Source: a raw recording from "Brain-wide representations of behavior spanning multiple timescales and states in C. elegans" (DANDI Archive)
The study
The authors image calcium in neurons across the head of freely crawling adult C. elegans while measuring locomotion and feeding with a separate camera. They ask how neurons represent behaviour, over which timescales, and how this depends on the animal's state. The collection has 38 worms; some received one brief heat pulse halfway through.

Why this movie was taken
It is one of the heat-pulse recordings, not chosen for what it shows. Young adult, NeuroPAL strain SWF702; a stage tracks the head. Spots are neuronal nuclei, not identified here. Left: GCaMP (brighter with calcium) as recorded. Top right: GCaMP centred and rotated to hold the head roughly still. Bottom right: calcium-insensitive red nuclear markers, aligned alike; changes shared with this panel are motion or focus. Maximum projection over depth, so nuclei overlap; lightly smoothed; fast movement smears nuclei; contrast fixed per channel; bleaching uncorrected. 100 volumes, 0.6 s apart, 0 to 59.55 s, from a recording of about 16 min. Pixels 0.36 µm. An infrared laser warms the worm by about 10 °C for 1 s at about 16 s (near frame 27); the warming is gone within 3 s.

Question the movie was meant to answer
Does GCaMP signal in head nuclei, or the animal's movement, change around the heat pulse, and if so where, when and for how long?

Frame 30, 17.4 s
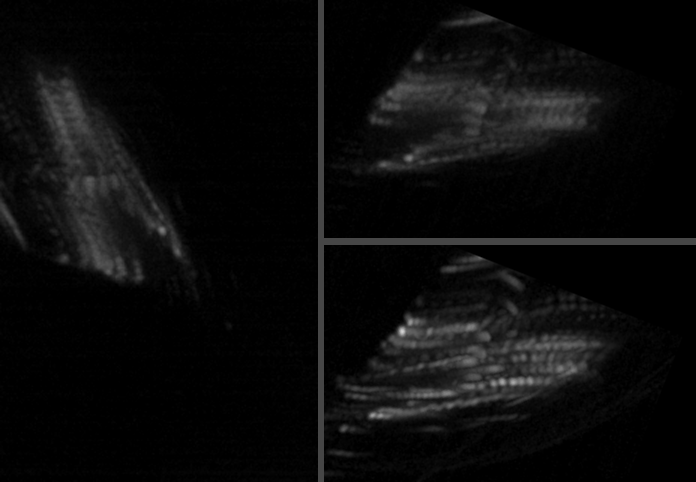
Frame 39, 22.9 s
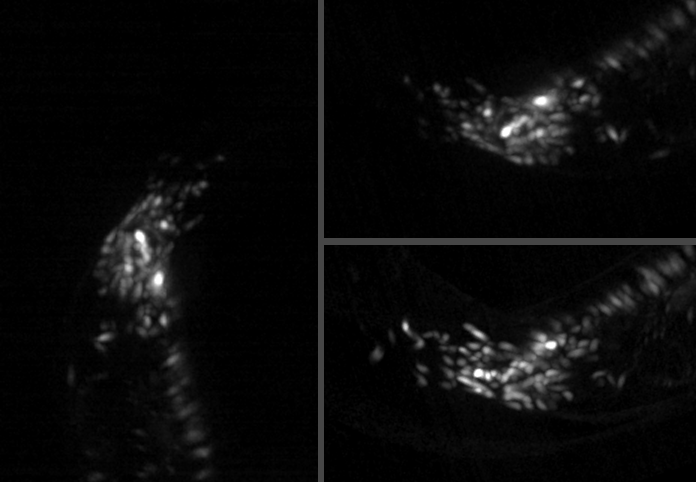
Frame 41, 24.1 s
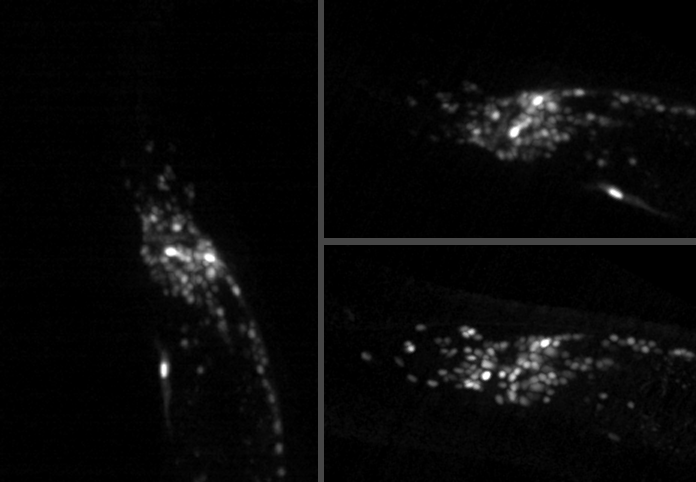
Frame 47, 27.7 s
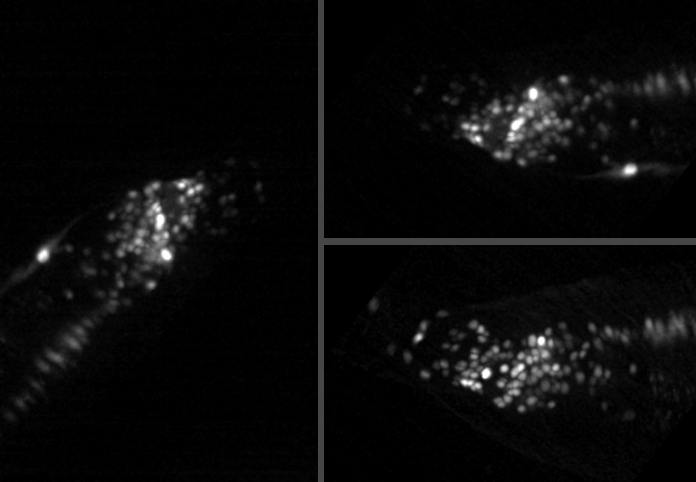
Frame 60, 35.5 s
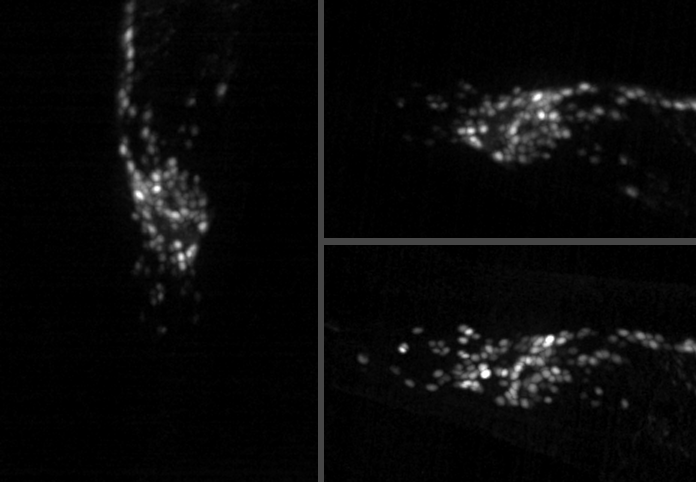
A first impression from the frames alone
Non-neuronal-looking cell fires one calcium transient of about 7 s during and after the post-heat reversal. Seen: the cell is a faint streak at 22.9 s, intensely bright in GCaMP at 23.5 s, dips at about 26.5-27.1 s, is bright again at 27.7 s and mostly gone by 31.3 s. GCaMP fills a tapered body and processes at both ends, while the red marker is very weak there, so it is unlike the round neuronal nuclei. It starts about 7 s after heat onset and spans the switch from backing to the deep ventral turn. Established: the head mesodermal cell lies dorsally, sends processes forward and back, and in other work fires with the defecation cycle (PMC10349088). Inference: the identity is a guess. The timing allows a defecation-cycle event, recruitment by the escape programme, or coincidence. The dip could be a change of depth or a real two-peaked transient.

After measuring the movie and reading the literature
Non-neuronal neck cell fires, likely the defecation signal
In four of six worms, two heated and two unheated, a single cell with long processes behind the head ganglia flashed once for several seconds, resembling a known non-neuronal cell that fires at each bowel movement, so the flash is probably ordinary and not a heat response, though defecation itself was not recorded.

What is not shown comes first. There is no marker for the cell, no record of expulsion and no interval between events, so the name of the cell and its link to defecation are inferences.

What is seen: while the heated worm is still backing, a cell behind the head ganglia, opposite the ventral cord, lights up. It is near 100 units before, 889 at 23.5 s, saturates the display, and is below half of peak about 8 s later. Its body is tapered with processes at both ends. The dip at 26-27 s may be pose or depth.

A like cell fires once in three of five other movies: one heated (22.3 s) and both unheated (43.3 and 48.7 s). Heat is therefore not needed. In two of the four worms a branch runs towards the ventral side, as described for the head mesodermal cell. That cell is known to fire about every 50 s with the anterior body contraction of defecation, about 12-fold, filling body and processes. Position, shape, size of rise and one event per clip fit.

Could the projection or excerpting make this? A maximum projection hides depth, and red at the cell is bleed-through, so slow depth change could shape the dip and the decay. It is unlikely to make the event: the ganglion's red is steady, and in the main movie and all three repeats the site was almost wholly in the field just before onset yet without the bright cell (91-100%), though one of these frames is smeared. The 60 s excerpt prevents measuring a period.

Two tests cut both ways. All four onsets fall in reversals, about a 3% chance judged afterwards, but three reversals ended within 1.5-3.3 s and the fourth 16 s later; 12 of 16 reversals had no seen event. A crude head-length measure shortened sharply at onset in two worms, weakly in one and not in the main movie.

Evidence against: half-decay from peak is 2.2-3.3 s, much faster than the published 9.55 s; a different sensor may explain it, untested. Two heated worms showed no event, one well in view.

The two heated worms with events agree in time, 6-7.5 s after the pulse. Light can induce a defecation cycle, so heat might, but two of four heated worms do not fit. I give that 8%. The nearest known paper is PMC10349088; little is left as new. The source paper could not be opened. The decisive check is to trace the cell through the 16-minute volumes and align it with heat and expulsion.

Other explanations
1. Heat or escape recruits the cell (about 10%). For: in 2 of 4 heated worms it starts 6-7.5 s after heat (22.3 and 23.5 s); blue light can induce a defecation cycle (PMC4657007). Against: 2 of 2 unheated worms show it; 2 of 4 heated worms do not; agreement within 1.2 s in a 50 s cycle has about a 5% chance.
2. Reversal-linked firing apart from defecation (about 12%). For: 4 of 4 onsets in reversals, faster decay than published hmc spikes, no head shortening in the main movie. Against: 12 of 16 listed reversals in these four clips, and 9 of 9 in the other two, have no seen event (not all fully in view).
3. A neuron, or a dorsal muscle arm (about 13%). For: no marker, fast decay. Against: spindle body, very low red, processes, recurrence at the same site.
4. Depth, focus or movement into view (about 3%). See full report.
5. Two peaks versus motion dip in the main movie: cannot tell.

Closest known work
Nearest, opened: PMC10349088: hmc spikes every 50 s with AVL and the anterior body contraction in freely moving worms, 12-fold, half-decay 9.55 s. Same: position, processes, large fast rise, occurrence without stimulus. Differs: dedicated GCaMP6 line with contractions scored; here pan-neuronal NLS-GCaMP7F, decay three to four times faster, defecation not scored, two events shortly after heat.
PMC12377808 (opened): hmc anatomy; same position and branches; no calcium imaging in the passages read.
PMC4657007 (opened): backing between body contractions; touch, vibration or blue light reset the cycle. No hmc imaging and no heat in the passages read.
PMC12507281 (opened): reversals coupled to defecation under nicotine.
PMC13277833 (opened): same strain, aversive state lowers defecation.
PMC9120479 (not opened, abstract only): AVL and DVB action potentials in defecation.
Left as new: only that this cell is visible in 4 of 6 clips of this pan-neuronal data set, and the unproven 2-of-4 timing after heat.

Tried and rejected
Red as a focus control at the cell: rejected, it tracks green. Baseline through the whole clip: the automatic peak often lands on nearby neurons, so few low-red detections exist before the events. In 391 the automatic peak jumps to a second nucleus with strong red further forward. Bright spot in main frames 37-39: another nucleus with red marker. Nuclei at the rear of 370 carry red and were rejected as hmc. Head shortening: tried; clear in 2 of 4, weak in 1, absent in the main movie. AVL co-firing, expulsion and interval over 16 min: could not be tested. My earlier statement that decay is 'similar or somewhat faster' than published is withdrawn: measured from peak it is three to four times faster.

